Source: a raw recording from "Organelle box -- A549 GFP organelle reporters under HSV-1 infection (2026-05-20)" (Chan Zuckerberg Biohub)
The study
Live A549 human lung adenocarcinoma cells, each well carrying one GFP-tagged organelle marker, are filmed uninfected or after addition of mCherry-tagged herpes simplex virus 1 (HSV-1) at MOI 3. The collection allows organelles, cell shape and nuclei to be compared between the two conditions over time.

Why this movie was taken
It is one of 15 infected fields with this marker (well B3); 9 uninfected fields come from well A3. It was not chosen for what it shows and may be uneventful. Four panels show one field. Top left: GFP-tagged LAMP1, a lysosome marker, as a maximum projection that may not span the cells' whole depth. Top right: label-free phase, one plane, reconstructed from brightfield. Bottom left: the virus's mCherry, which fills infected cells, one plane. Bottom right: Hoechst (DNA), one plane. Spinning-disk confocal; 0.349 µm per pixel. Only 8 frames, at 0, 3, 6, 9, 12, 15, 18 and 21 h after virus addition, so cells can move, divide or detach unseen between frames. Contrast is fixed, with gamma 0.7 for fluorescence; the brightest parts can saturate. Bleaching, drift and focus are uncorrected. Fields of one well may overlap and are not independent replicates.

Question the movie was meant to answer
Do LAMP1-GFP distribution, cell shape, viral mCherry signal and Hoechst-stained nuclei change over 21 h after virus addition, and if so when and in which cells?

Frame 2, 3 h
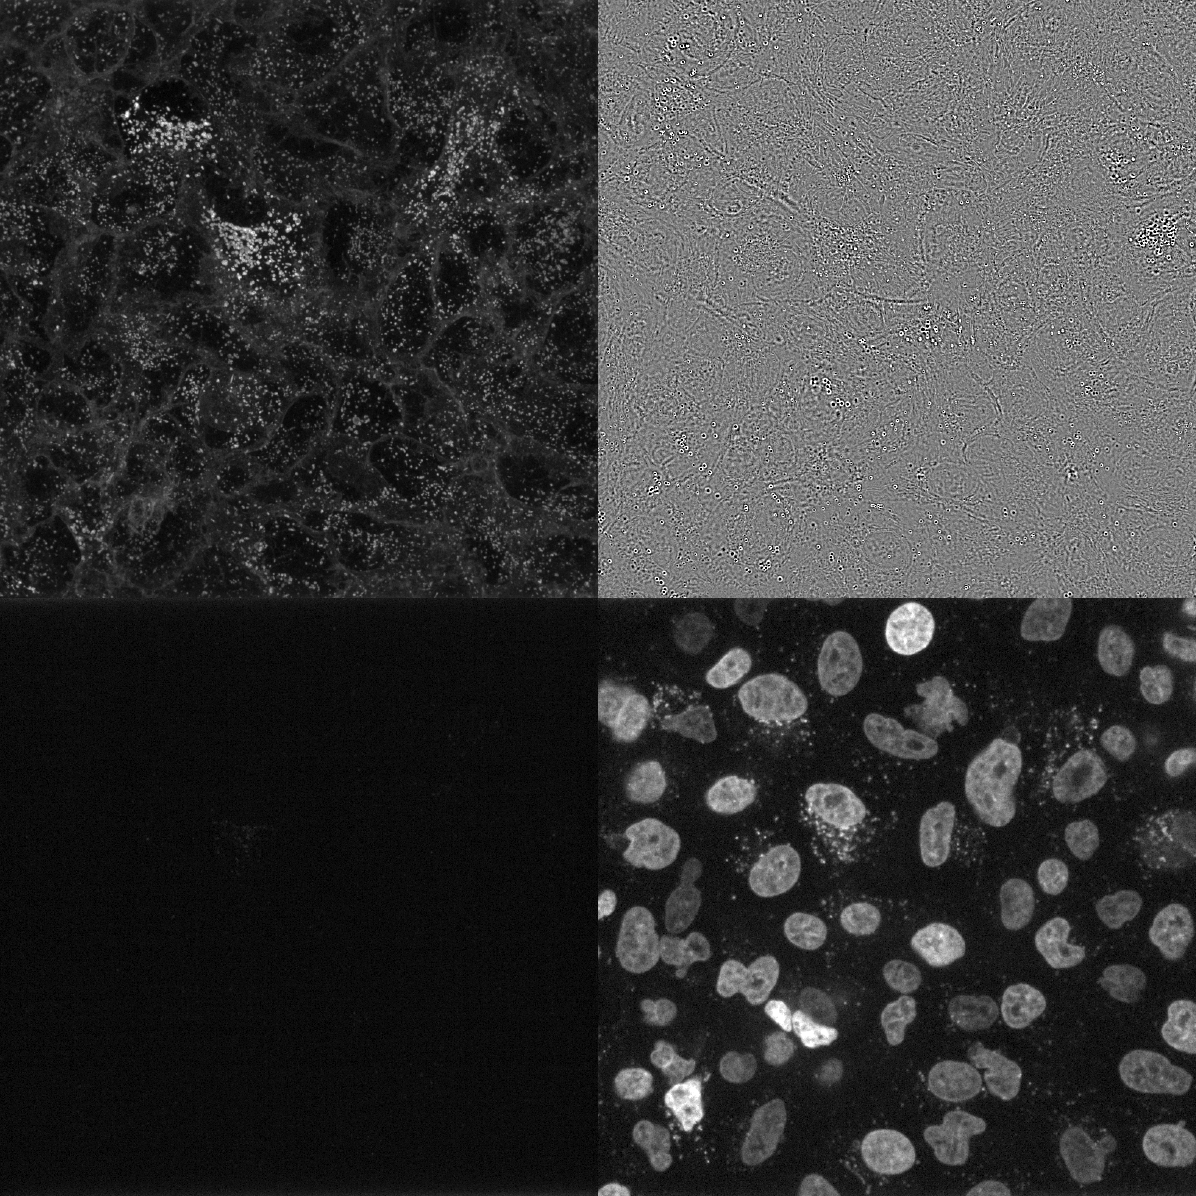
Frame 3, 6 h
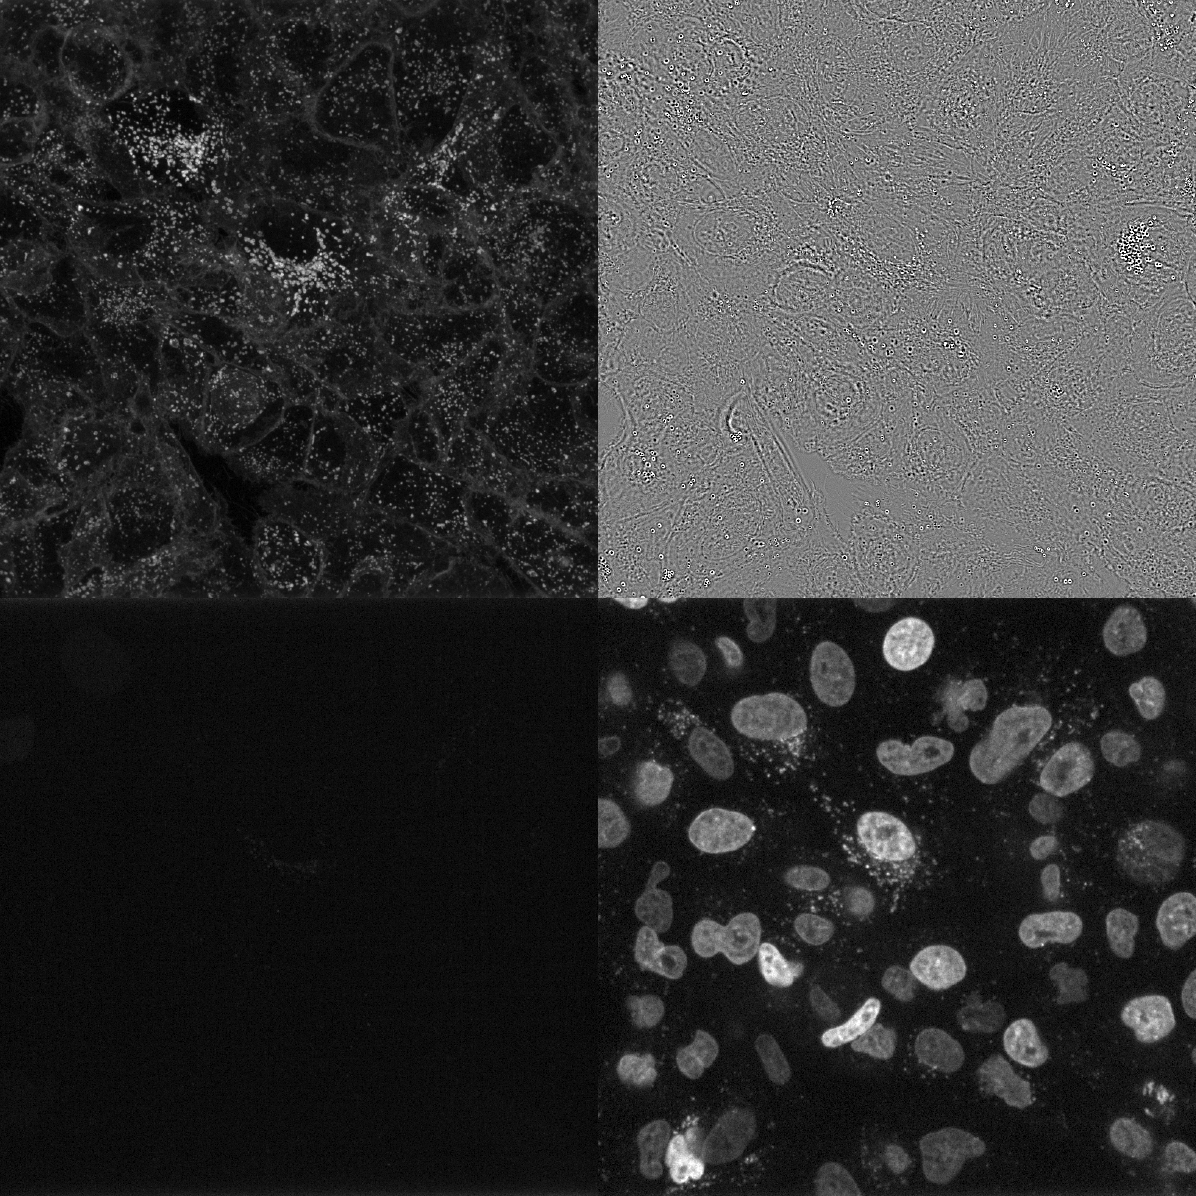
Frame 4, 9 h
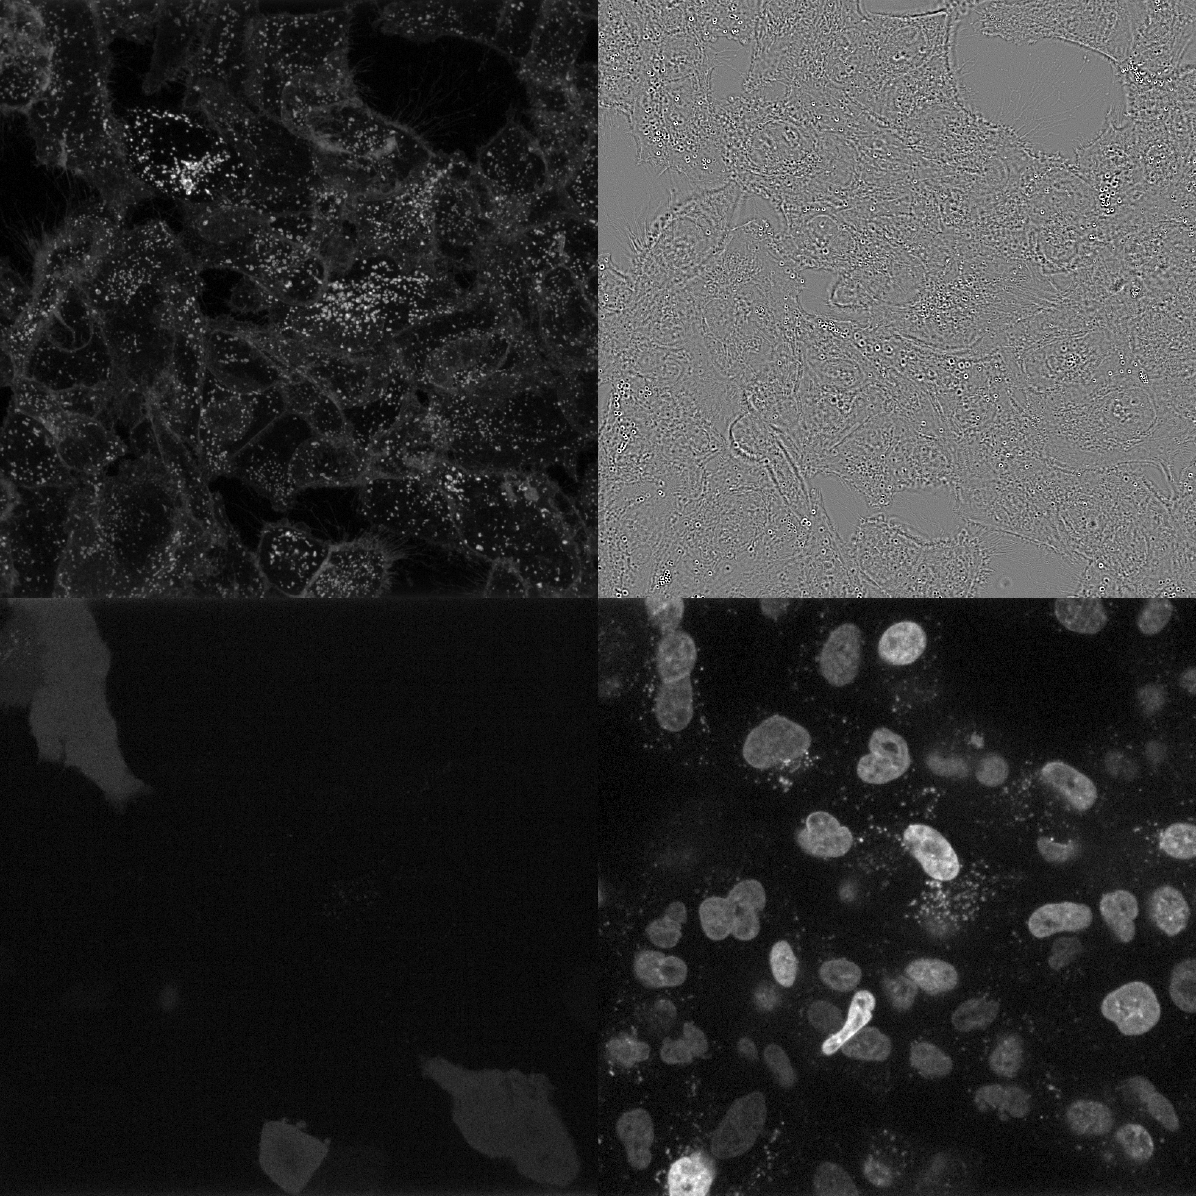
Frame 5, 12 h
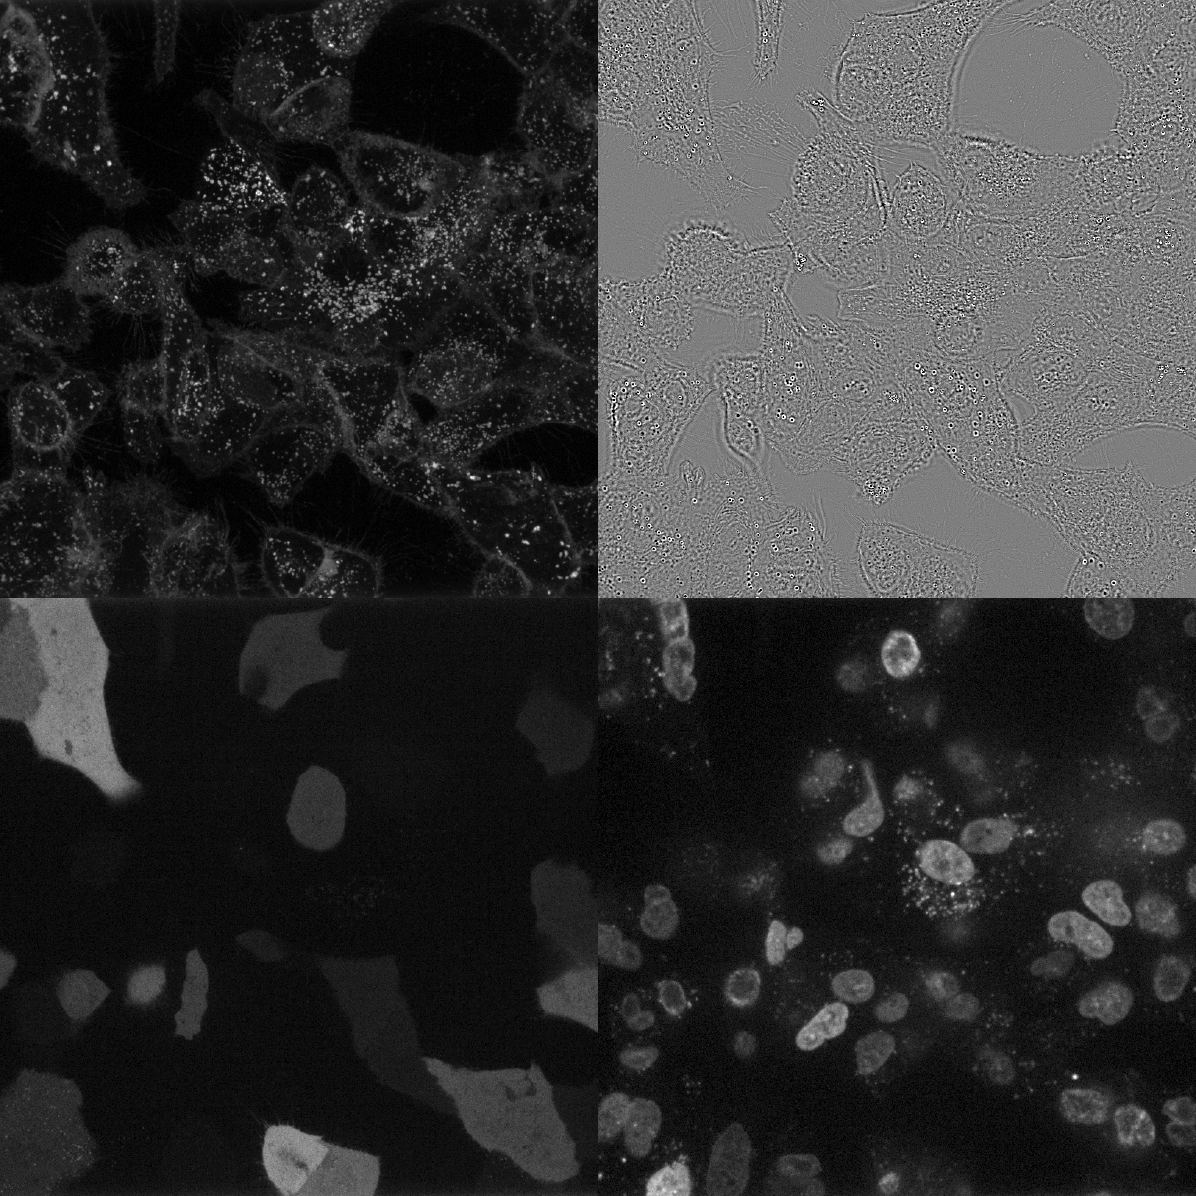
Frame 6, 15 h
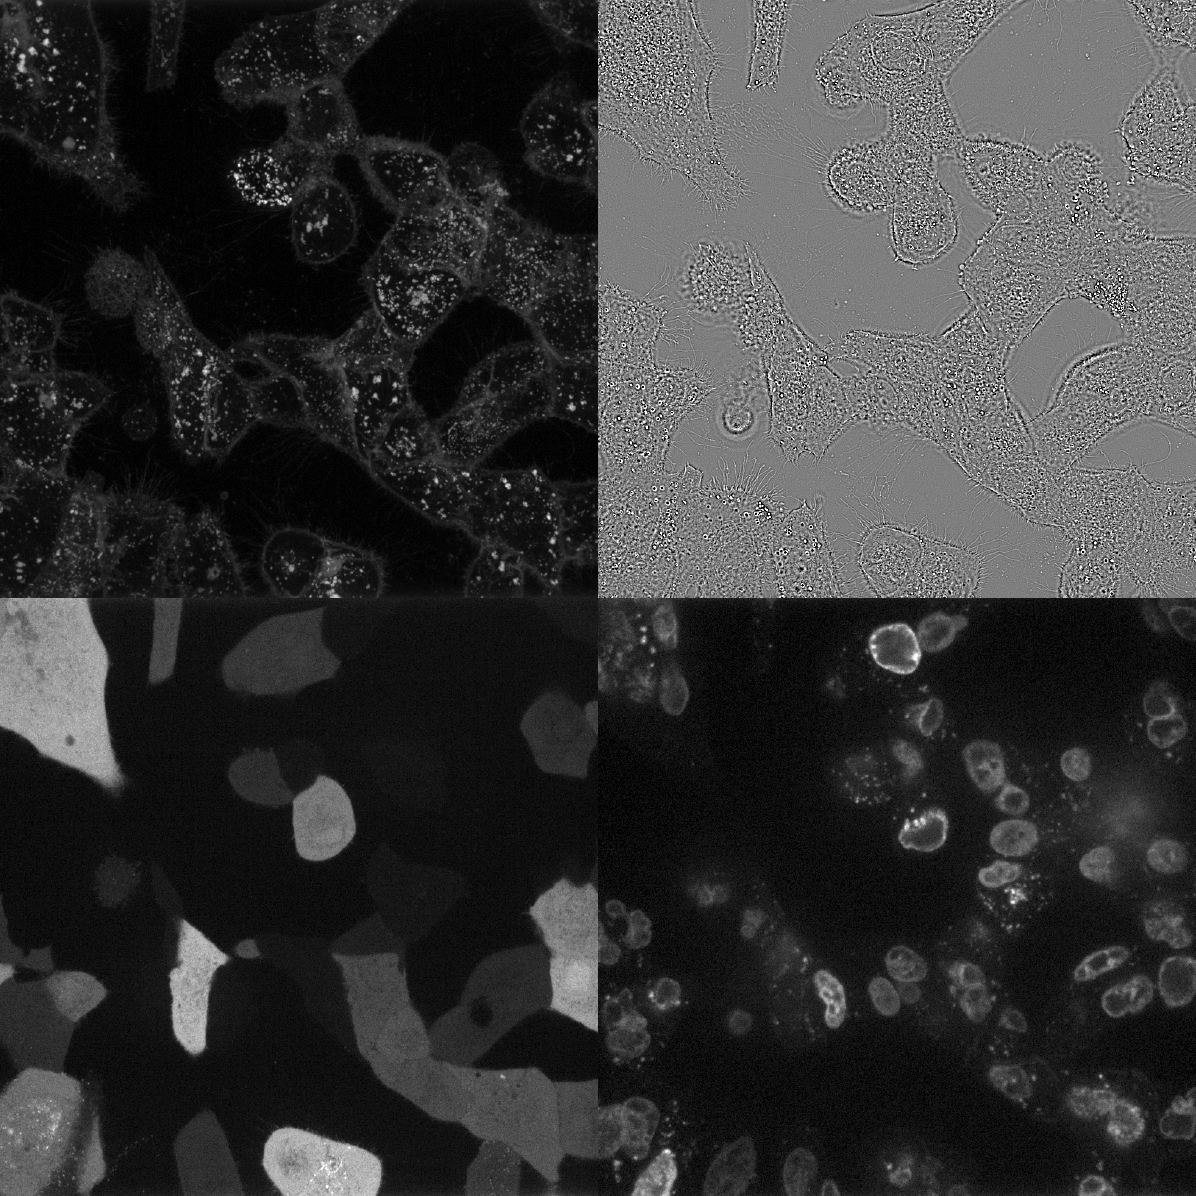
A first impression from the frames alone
The sheet retracts beside cells that show no viral mCherry. Frames: gaps open at 6-9 h between elongated, taut cells that are mCherry-negative, and some gaps are spanned by thin LAMP1-bearing threads. The early mCherry-filled cells lie elsewhere and are still spread. Earlier notes report that two uninfected fields close their gaps instead, although they started sparser. Inference: virion components, early gene products below detection or signals from infected neighbours may loosen adhesion before the reporter appears. Maturation lag of mCherry could also explain the order.

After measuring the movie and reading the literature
Infected cell sheets open before viral glow appears
After herpes virus is added, a closed sheet of lung cells starts pulling apart at 6 to 9 hours, and 11 of the first 15 gaps have no virus-glowing cell beside them, but gaps sit no farther from glowing cells than chance predicts and nearly all remaining cells glow by 21 hours.

Three tests that the causal claim needs cannot be run here: a stain for early viral protein in gap-bordering cells, inactivated virus, and an uninfected sheet of equal density. What follows on cause is inference.

Seen: the infected sheet pulls apart. B3_5 has no substantial gap at 0 or 3 h, then gaps cover about 1 % at 6 h, 11 % at 9 h and 44 % at 21 h, at any of three thresholds for onset. Phase shows bare substrate there and LAMP1-bearing threads stretch across it, so spread cells withdrew. Three of three infected fields, all from one well, do this; none of three uninfected fields, from another well, does. The controls start far sparser; one stays closed for its last 6 h after becoming confluent.

Seen: many early gaps lack a glowing neighbour. No mCherry-positive cell lies within 5 µm of 11 of 15 gaps at 6 h and 9 of 34 at 9 h. The two gaps named by the first reader are 48 and 79 µm away from one. But gaps placed at random would touch an expresser just as often: 4.0 expected and 4 seen at 6 h, 24.4 expected and 25 seen at 9 h. Faint expressers already exist at 6 h, and 6 of 11 gaps in the main field at 9 h touch one. An earlier, stricter ring test did suggest avoidance; it counted threads over bare substrate as cell.

Inferred: these are mostly infected cells whose contacts fail before the reporter can be seen. Positive tissue reaches 84-93 % at 15 h and 95-97 % at 21 h, and HSV-1 mCherry onset scatters over more than 3 h between cells (PMC5671993). Broken contacts are ordinary herpes cytopathology (PMC10317221). Against a strict order of retraction then expression, negative cells beside gaps do not turn positive detectably sooner than others; only 6 of 30 could be followed from 6 to 15 h, 5 becoming positive. Later positivity may include second-round infection. Passive tearing fits the chance placement equally well, and a long-range signal is not excluded.

Imaging limits: the opening cannot come from the GFP projection, since single-plane phase agrees. The label 'mCherry-negative' could partly come from imaging, because mCherry is one plane with a detection floor and may miss thin margins. Three-hour sampling hides the exact order. Two counted gaps may be dark cytoplasm of a lysosome-bright cell. What is left as new is a description of timing in one well.

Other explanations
1. Passive tearing by tension or by loss of cells elsewhere (about 15 %). For: taut cells; chance placement of gaps relative to expressers fits it as well as the best explanation does. Against: detected nuclei hardly fall before the first gaps (3 to 6 h: 70 to 74, 80 to 76, 79 to 73); retraction threads show living cells withdrew. Can coexist.
2. Signal from infected cells loosens uninfected bystanders (about 7 %). For: a paracrine effect on DNA synthesis is known (PMC4621119). Against: no short-range relation to expressers and near-universal later positivity. A long-range diffusible signal would leave no such relation, so it is not excluded.
3. Virion components act before gene expression (about 4 %). Against: no gap at 3 h in 3 of 3 fields. Delayed effects not excluded.
4. Well, density or light effect: B3 starts at 69-81 nuclei, A3 at 25-31 (about 9 %). Against: A3_2 stays intact once confluent, but at slightly lower density and for only 6 h.
5. Pure display, focus or projection artefact: rejected for the opening itself (phase agrees). For the 'mCherry-negative' label it is only partly rejected: one mCherry plane and a detection threshold can miss thin or faint cells.

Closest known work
Nearest: PMC5671993 (opened, passages read): mCherry HSV-1 at MOI 5 in Vero, live; onset differs by >3 h between cells. Same: asynchronous onset of an HSV-1 mCherry reporter at similar MOI. Differs: NLS-mCherry from CMV promoter, most onsets at 100-300 min, no sheet retraction in the passages read.
PMC10317221 (opened, passages read): CPE defined as rounding and breakage of cell-to-cell contacts; VP22-null virus makes all fibroblasts GFP-positive without CPE. Same: contact breakage is known CPE, separable from a reporter. Differs: the opposite order, no 6-9 h gap timing.
PMC10385634 (opened, passages read): ICP4-linked Rap1b/CDC42/RAC1 and actin remodelling, Rap1b raised at 6 hpi in corneal cells. Candidate mechanism only.
PMC4621119 (opened, passages read): paracrine induction of DNA synthesis in uninfected cells; no adhesion effect in the passages read.
PMC6249643 (opened, passages read): label-free HSV-1-GFP imaging in HeLa, refractive change late; no sheet retraction in the passages read.
PMC13431605 (not opened, abstract): US3 remodels actin.
PMC13011426 (opened, no match for my terms).
Left as new: only the descriptive timing, in one A549 LAMP1-GFP well, that gaps open at 6-9 h next to cells not yet visibly expressing.

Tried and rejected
1. Narrow-ring test (about 5 µm, strict mask) suggested gap borders avoid mCherry: 9 h .321 vs null .487±.059 (B3_14), .144 vs .302±.077 (B3_8), .143 vs .157±.070 (B3_5); 6 h .013 vs .171±.100 (B3_14). This favours the first reader. I set it aside because the ring includes thread-covered substrate belonging to no cell; with a median-filtered mask the effect is gone by area and by gap count. The choice of mask matters.
2. Gap-bordering negatives turning positive sooner (9/18 vs 24/88): a field effect, stratified OR 1.39 p 0.54 at 6 h, OR 2.01 p 0.26 at 9 h. Not detected rather than shown absent; numbers are small.
3. More expressers beside gaps at 9 h (31/64 vs 19/69, p 0.02): weakens to p 0.09 when stratified; no claim made.
4. Granules coinciding with LAMP1-rich clusters counted as mCherry (1.3 % at 0 h in B3_5): probably autofluorescence or bleed-through, suppressed by a median filter in a check. A check's distance of 49.6 µm for the wedge becomes 48 µm, and 3.8 µm for the upper gap becomes 79 µm.

